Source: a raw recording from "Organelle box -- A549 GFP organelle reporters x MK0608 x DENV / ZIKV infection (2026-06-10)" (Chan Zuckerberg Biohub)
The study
Live A549 human lung adenocarcinoma cells carrying one GFP organelle marker and one mCherry virus reporter are imaged in 3D on a spinning-disk confocal, with or without dengue or Zika virus, in MK-0608 (an inhibitor of viral genome replication) or DMSO vehicle.

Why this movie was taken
It is one field of nine from well 01, uninfected with 30 µM MK-0608, a drug-only control. Companion movies show uninfected DMSO cells and Zika-infected cells with either treatment. Top left: GFP-G3BP1 (stress-granule marker), maximum projection that may not span the whole cell depth. Top right: label-free phase, one plane. Bottom left: mCherry pAL17, a ZIKV translocation sensor; from general knowledge, such sensors are anchored in the endoplasmic reticulum and move to the nucleus when cut by viral protease. Bottom right: merge, GFP green, mCherry magenta. Four frames, at 0, 6, 12 and 18 h after the first; 0.352 µm per pixel. Fluorescence has gamma 0.7 and fixed contrast, and the brightest parts can saturate. Bleaching, drift and focus are uncorrected. Cells can move, divide or detach unseen between frames.

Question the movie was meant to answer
Without virus but with the drug, how do G3BP1, the sensor and the cells look over 18 h, as a comparison for the other conditions?

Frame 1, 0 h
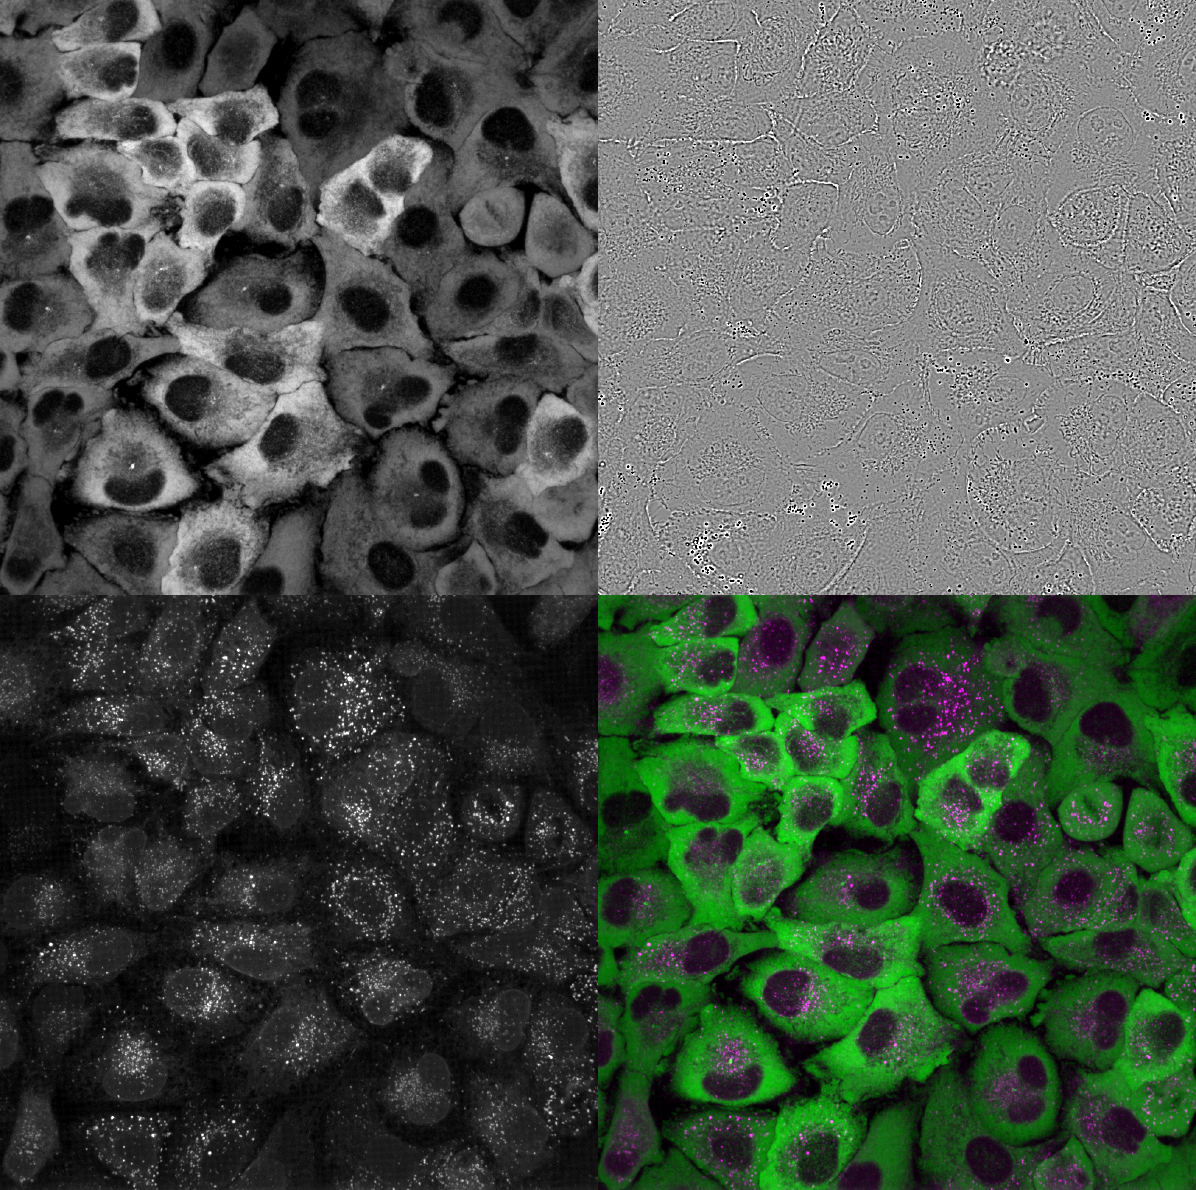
These are A549 lung epithelial cancer cells in a nearly confluent sheet, carrying two reporters of the response to virus. G3BP1 is an RNA-binding protein, normally dispersed in the cytoplasm. When stress stalls translation, released mRNA lets it condense into many stress granules. The pAL17 sensor should stay in the cytoplasm until Zika protease frees its mCherry to enter the nucleus. MK-0608 is a nucleoside analogue aimed at the viral polymerase, so with no virus this well asks whether the drug alone stresses cells or shifts either reporter.

At the start, the cells look unstressed. G3BP1 fills the cytoplasm smoothly and is kept out of nuclei; its level differs between neighbours, probably through unequal expression. Many cells hold one or two small spots beside the nucleus, perhaps at the centrosome, unlike the scattered granules of a stress response. The sensor is brightest in cytoplasmic puncta, often clustered near the nucleus. These are possibly lysosomes, where mCherry resists degradation (PMC10085801). A weaker pool fits the expected ER anchor: in several cells with lobed nuclei a faint haze follows the nuclear outline and brightens slightly at its rim, as the ER-continuous nuclear envelope would. This haze is present from the start and is the baseline for judging cleavage. One rounded cell has a narrow central band that excludes G3BP1 and a clear centre free of sensor puncta, so it is probably in metaphase. A rounded neighbour without a sharp nucleus may also be in or entering mitosis, so cells are cycling. Lobed and paired nuclei are already present, so they cannot be counted as later changes.

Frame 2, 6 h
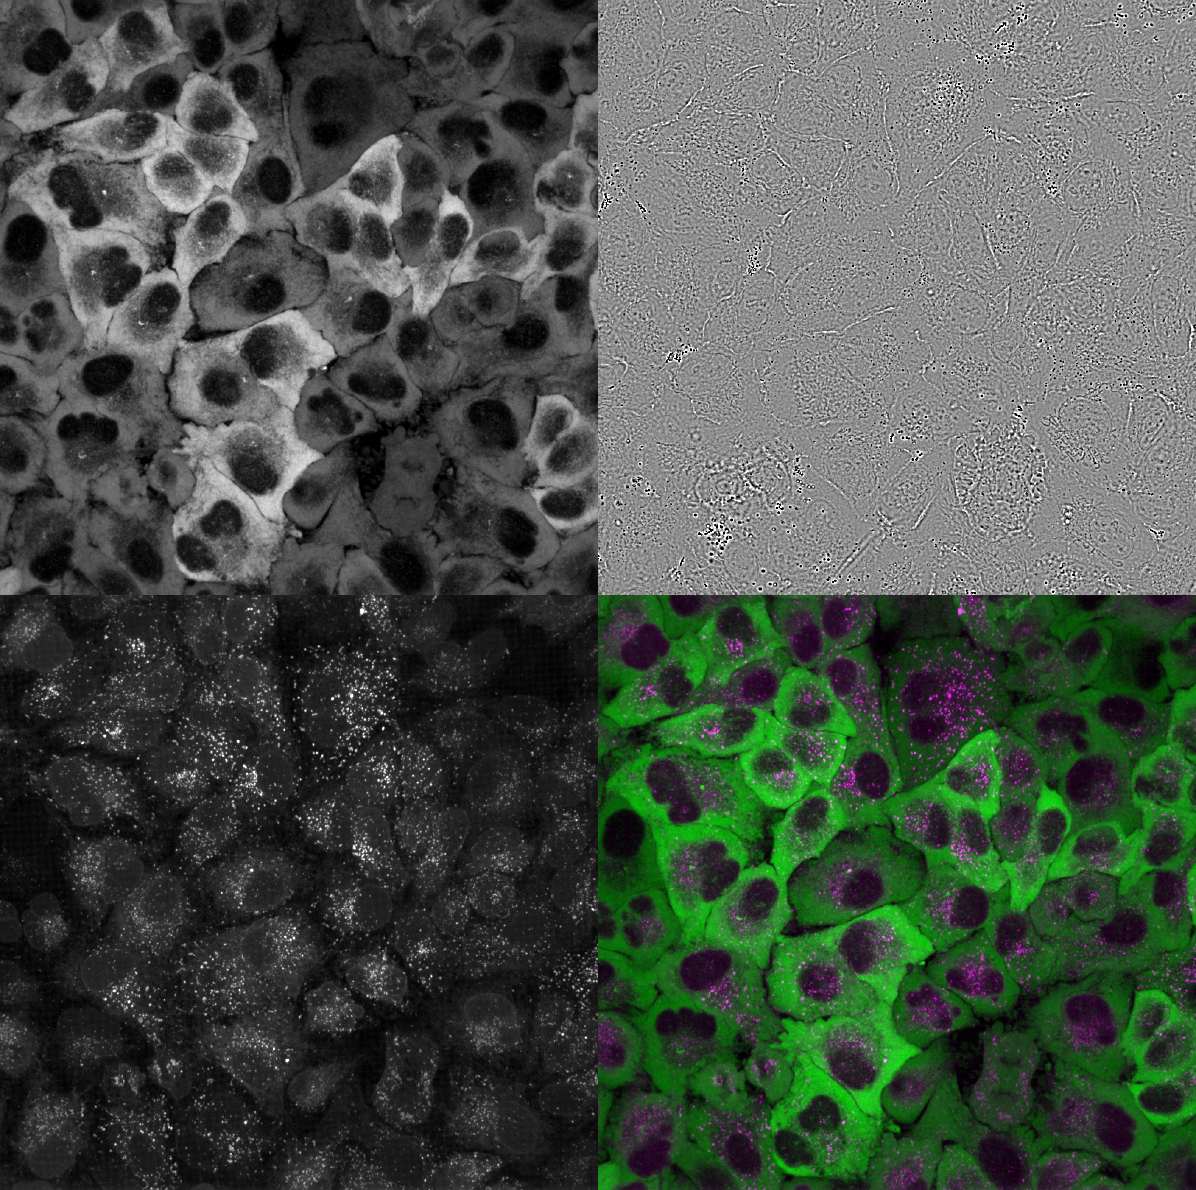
The sheet keeps growing and rearranging under the drug, with no sign of a stress response. One cell is caught in anaphase: it has elongated, and two parallel bands that exclude G3BP1, presumably the separating chromosomes, lie across it about 12 µm apart. Chromosome segregation can therefore still proceed in MK-0608, although a single mitosis says nothing about rate. Elsewhere two pairs of small, abutting cells with compact nuclei, one on each side of the field, look like sisters that have recently divided. Where two strongly expressing neighbours sat together there are now about four similarly bright cells, and near the field edge a single bright cell has given way to two or three. Division is the simplest cause, though migration could contribute. Cells have spread into several of the earlier gaps, while a gap strewn with cell remnants flanks the anaphase cell, probably where it drew in its edges to round up.

G3BP1 remains smoothly cytoplasmic, and most spots are still single or paired beside nuclei. Their number has not risen, which argues against stress granules. The sensor stays in perinuclear puncta, and the faint haze over nuclei is no stronger than at the start, as expected without viral protease. A few nuclei are multilobed with small satellites, perhaps micronuclei from faulty segregation; lobed nuclei were present at the start, so the drug cannot be blamed.

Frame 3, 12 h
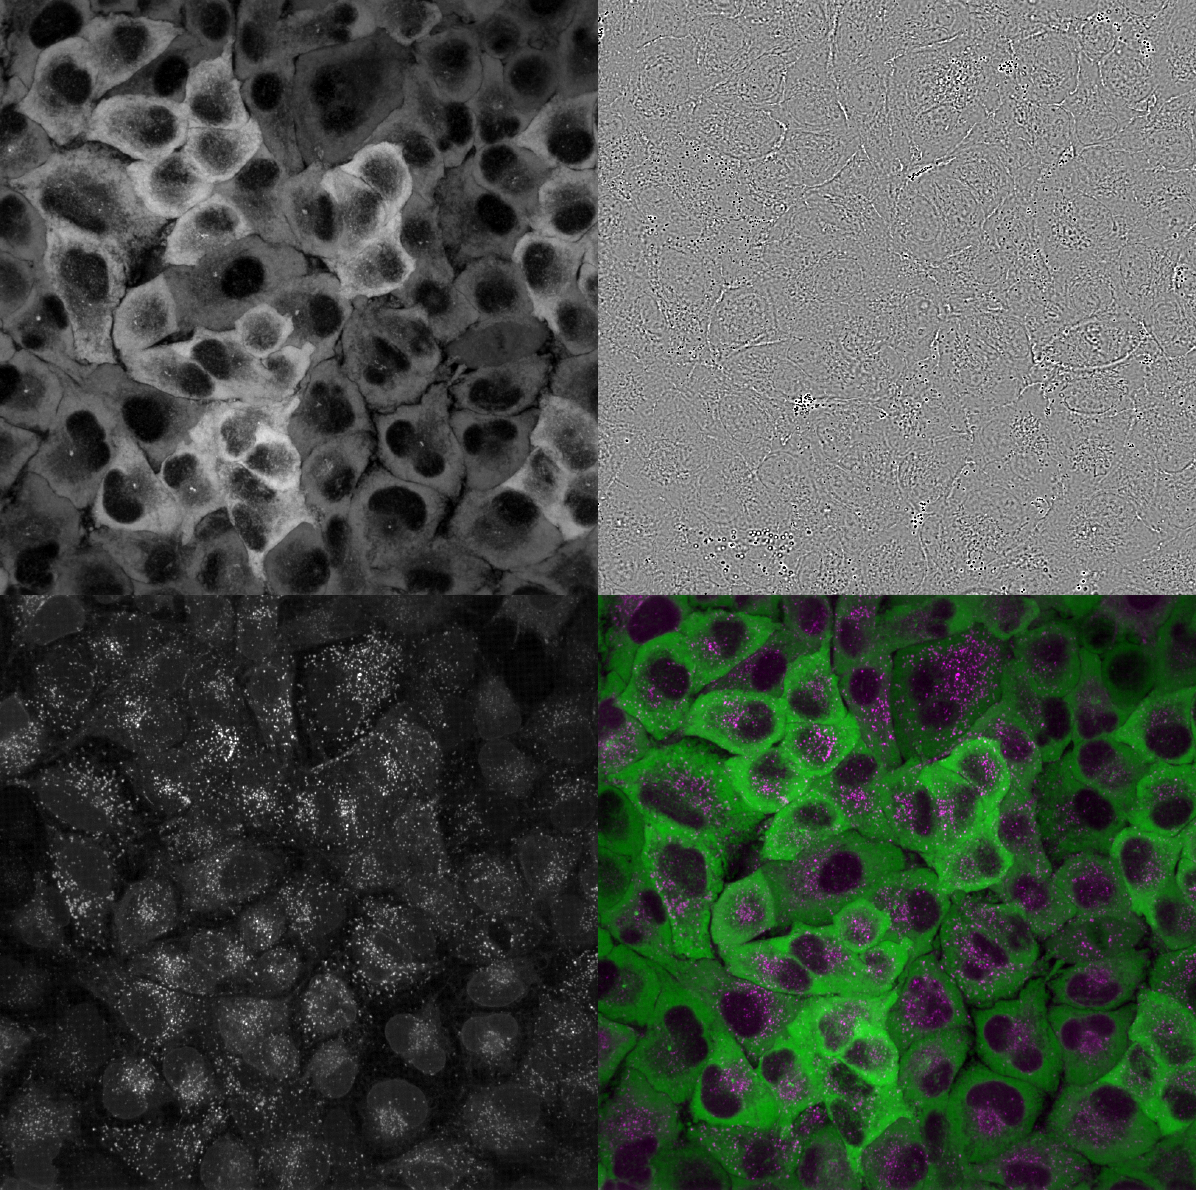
The sheet keeps proliferating and tightening under the drug. In the lower strongly expressing group, one or two broad cells have given way to a knot of smaller ones, probably through division, though neighbours could have moved in. Cells have also closed most of the gap beside the 6 h anaphase cell. Two cells of similar G3BP1 level, each with a lobed nucleus, now lie side by side there, aligned as the two chromosome sets were. They may be its daughters, which would mean division finished and left misshapen nuclei, but six hours is too long to link them with confidence.

A different, lens-shaped cell has lost its G3BP1-free nucleus. Only a faint irregular shadow remains at its centre, where the sensor also leaves a dark hole, as condensed chromosomes would. The cell is therefore probably in mitosis with its nuclear envelope broken down.

G3BP1 remains smooth, with the same few juxtanuclear spots and no scattered granules. Nuclei look partly filled in the small, bright cells, probably because cytoplasm overlaps them in projection. The sensor remains punctate. In several cells with lobed nuclei its faint haze matches the nuclear outline and stands out against very dim cytoplasm. It is no brighter than the nuclear haze at 0 h, so it more likely reflects sensor in the nuclear envelope or a little free mCherry than new cleavage.

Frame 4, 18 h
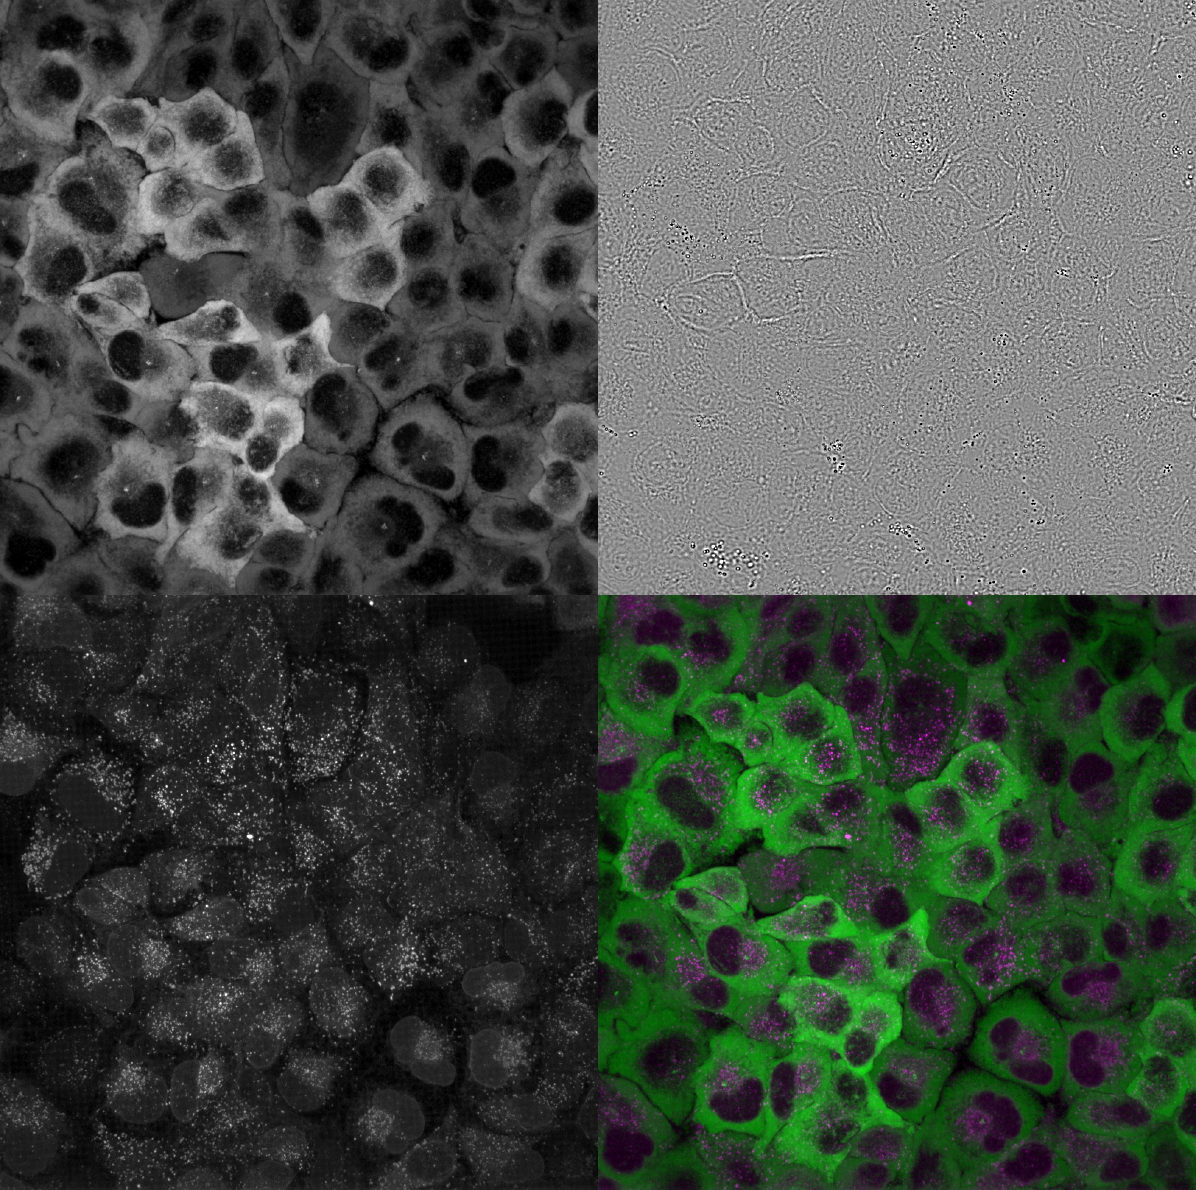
The cells keep cycling and remodelling the sheet under the drug, still without a stress response. The lens-shaped cell is gone, and cells with small G3BP1-excluding nuclei fill its place, consistent with completed mitosis, though I cannot link daughters to it. Near the edge of the strongly expressing cells, one bright cell has given way to two small ones pressed together along a straight boundary, which look like new sisters. Beside them, a dim cell probably seen with a clear nucleus at 12 h has turned smooth, with only a faint central shadow. It may be entering mitosis, but no chromosome plate shows and sensor puncta cover the shadow, so overlying cytoplasm could also hide its nucleus. The lower bright knot remains crowded with small cells.

G3BP1 remains smooth. In several cells with horseshoe or paired-lobe nuclei, its spot lies in the nuclear hollow where sensor puncta also gather. That fits a centrosomal site collecting lysosomes along microtubules, though neither is labelled. One two-lobed cell has probably persisted undivided since 12 h.

The sensor stays punctate, with dimmer puncta than at the start. Its faint haze still follows the outlines of lobed nuclei, but nuclear signal across the sheet has stayed level since 0 h, so there is no progressive nuclear accumulation. Over 18 h, then, the drug alone triggers neither visible granules nor sensor translocation; subtler effects on growth need the DMSO comparison.

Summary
A549 cells form a nearly confluent epithelial sheet and report two responses to virus. G3BP1 stays dispersed while translation is normal and condenses with released mRNA into granules under stress. The pAL17 sensor should send mCherry to the nucleus only after viral protease cuts it; a similar ER-anchored dengue reporter works this way (PMC9640912). MK-0608 targets the viral polymerase, so uninfected cells give neither reporter an obvious trigger unless the drug itself stresses them.

From 0 to 18 h, G3BP1 stayed smoothly cytoplasmic, apart from one or two spots beside some nuclei. The sensor stayed mainly in cytoplasmic puncta, with a faint haze outlining some nuclei from the first frame on. The sheet kept cycling: one cell was probably in metaphase at 0 h, one in anaphase at 6 h and one probably in mitosis at 12 h, and likely sister pairs appeared at 6 and 18 h. Strongly expressing groups came to contain more, smaller cells, most simply through division, and cells filled several gaps. Lobed nuclei were present throughout. Widespread rounding, detachment or death did not appear.

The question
Largely answered for this field. With the drug and no virus, G3BP1 remains diffuse, the sensor remains punctate without rising in nuclei, and the sheet stays attached and dividing; the 6 h anaphase is the firmest evidence of division. By rough automatic counts, compact G3BP1 spots went from 69 to 52, while in a companion Zika field without drug they rose from 87 to about 500. Here about a quarter of measured nuclei exceeded their cytoplasm in sensor signal by 30% or more at every time, against about 60% in that Zika field from 6 h. The baseline is therefore usable, and the sensor does respond in infected wells. Two uninfected vehicle fields also kept diffuse G3BP1 and punctate sensor, and lobed nuclei occur there too. Granules can form and dissolve within hours, so brief ones could be missed. The nuclear haze limits detection of weak cleavage. Whether the drug alters division rate or nuclear shape needs counts across replicate wells, and its antiviral activity needs the infected wells.

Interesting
1. G3BP1 spots sit in the hollows of horseshoe or paired-lobe nuclei, where sensor puncta gather (clearest at 18 h, already present at 0 h). They may mark centrosomes. The association is moderately sure, the identity a guess. Stain pericentrin and a second granule protein, and check untagged G3BP1.

2. The sensor is mostly punctate, with only a faint nuclear-rim signal that looks ER-like. Its puncta dim with time: the number of bright ones fell by about a third by 18 h while the total stayed similar. Two uninfected vehicle fields fell by about a sixth and a fifth, so dimming does not require the drug. The sensor may be turned over in lysosomes, or the reporter may aggregate. The pattern and dimming are sure; the cause is not, because of bleaching, focus and dilution by division. Co-image LAMP1 and an ER marker, block lysosomal degradation, and vary light exposure.

3. A very large cell, poor in G3BP1 and rich in sensor puncta, apparently persists undivided through all four frames with a large, at first two-lobed nucleus. It may be polyploid or senescent. Persistence is fairly sure, cause unknown. Measure DNA content and senescence markers, and compare the frequency of such cells in DMSO, with frequent imaging.

